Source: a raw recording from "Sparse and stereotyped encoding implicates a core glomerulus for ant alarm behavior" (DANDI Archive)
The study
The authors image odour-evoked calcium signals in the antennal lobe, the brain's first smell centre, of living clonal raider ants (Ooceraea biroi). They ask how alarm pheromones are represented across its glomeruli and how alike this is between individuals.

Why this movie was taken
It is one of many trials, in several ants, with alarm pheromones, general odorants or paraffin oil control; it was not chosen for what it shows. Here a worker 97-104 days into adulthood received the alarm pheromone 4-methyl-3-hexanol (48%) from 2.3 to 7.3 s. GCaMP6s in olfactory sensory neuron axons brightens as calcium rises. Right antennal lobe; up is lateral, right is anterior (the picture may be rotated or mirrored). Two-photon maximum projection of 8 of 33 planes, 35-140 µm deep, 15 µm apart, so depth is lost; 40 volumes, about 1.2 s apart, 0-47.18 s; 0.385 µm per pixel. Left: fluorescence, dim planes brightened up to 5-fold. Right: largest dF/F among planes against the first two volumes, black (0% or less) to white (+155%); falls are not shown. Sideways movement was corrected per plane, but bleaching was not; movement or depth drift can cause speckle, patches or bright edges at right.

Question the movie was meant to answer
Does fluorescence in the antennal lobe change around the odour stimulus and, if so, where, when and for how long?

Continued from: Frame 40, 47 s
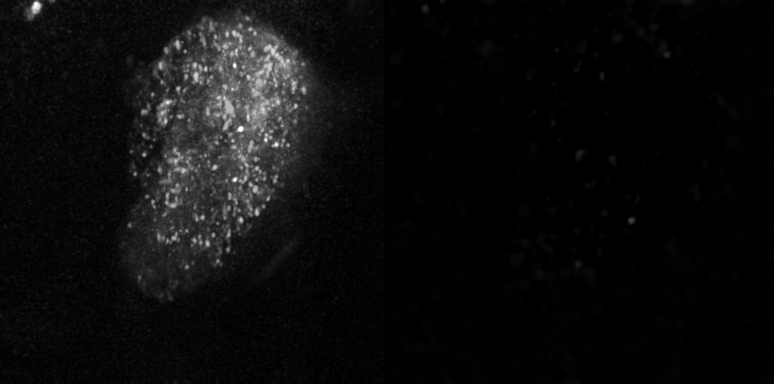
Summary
In ants, olfactory sensory neurons carry odour information from the antenna into the antennal lobe. In insects generally, axons sharing a receptor converge on one glomerulus, so GCaMP6s in these terminals reports which receptor classes are driven. Here the pheromone was given from 2.3 to 7.3 s. A ring-like lateral patch brightened first, from 4.8 s, and was already dimming by 8.5 s. An anterolateral patch began to rise by 7.3 s, a medial oval by 8.5 s, and both reached the map's ceiling at 9.7 s, when a weaker band around an angular patch was also bright. Calcium probably entered terminals in only a few of the roughly 500 glomeruli, as reported for other alarm pheromones in this species (PMC11265976). The anterolateral core touched the ceiling until about 16 s, while its medial lobe faded from about 12 s; the patch had halved by about 20 s, declined steadily, and was a faint remnant by 37.5 s. Repeated brain displacements, probably from muscle, gut or haemolymph, added speckle and crescents throughout. By 47 s the terminals were at or near baseline.

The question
The movie answers this partly. Fluorescence does rise around the stimulus, in a few compact places. The anterolateral patch is the clearest: it emerges at 7.3–8.5 s, saturates the map from 9.7 s, stays above half its peak for about 12 s, is dim at 27 s and is nearly gone at 37.5 s, so it lasts roughly 30 s. The medial oval (from 8.5 s, best at 9.7–12.1 s) and the angular patch (from about 6 s, mostly gone by 23–27 s) are likely responses, though movement blurs their durations. These three sites rise with the same delay in another trial of this ant with the same odour; a paraffin oil trial in another ant shows only movement speckle. The lateral ring (4.8–8.5 s) is uncertain, because that repeat lacks it and its site also lights up with movement. Depth superposition prevents counting glomeruli, the ceiling hides the true peak, falls are not shown, and about 15% bleaching could hide a small residual. Without this ant's own oil trial, the movie alone cannot show that the pheromone itself caused the rises.

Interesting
Calcium at the main sites rises about 5 s after the nominal odour onset, peaks after the valve closes and outlasts it by tens of seconds. The delay recurs in the repeat and in another ant, and a later study with this type of olfactometer reports a 3 s delay in redirecting air through the vial (PMC11265976), so late arrival probably explains much of it. A lasting input could prolong alarm, but odour lingering in the apparatus or on the antenna is equally plausible. I am fairly sure of the persistence, not of its meaning. A photoionisation detector at the antenna, antennal spike recordings and shorter pulses would separate these.

The lateral ring appears while the lobe is as still as at rest, before the other sites, yet does not recur. It could be spontaneous firing, an unreliable early input or a small local depth shift. I am unsure which. Finer depth sampling over many odour and oil trials would test it.

The brain swings repeatedly between similar positions, with a surge near odour onset. Movement is very likely; a link to alarm is not supported, since a weaker shift came before the odour and an oil trial in another ant shows a similar jolt as the valve opens. Comparing oil trials in this ant while filming body and antennal movements, with a calcium-insensitive second label to track the tissue, would test it.

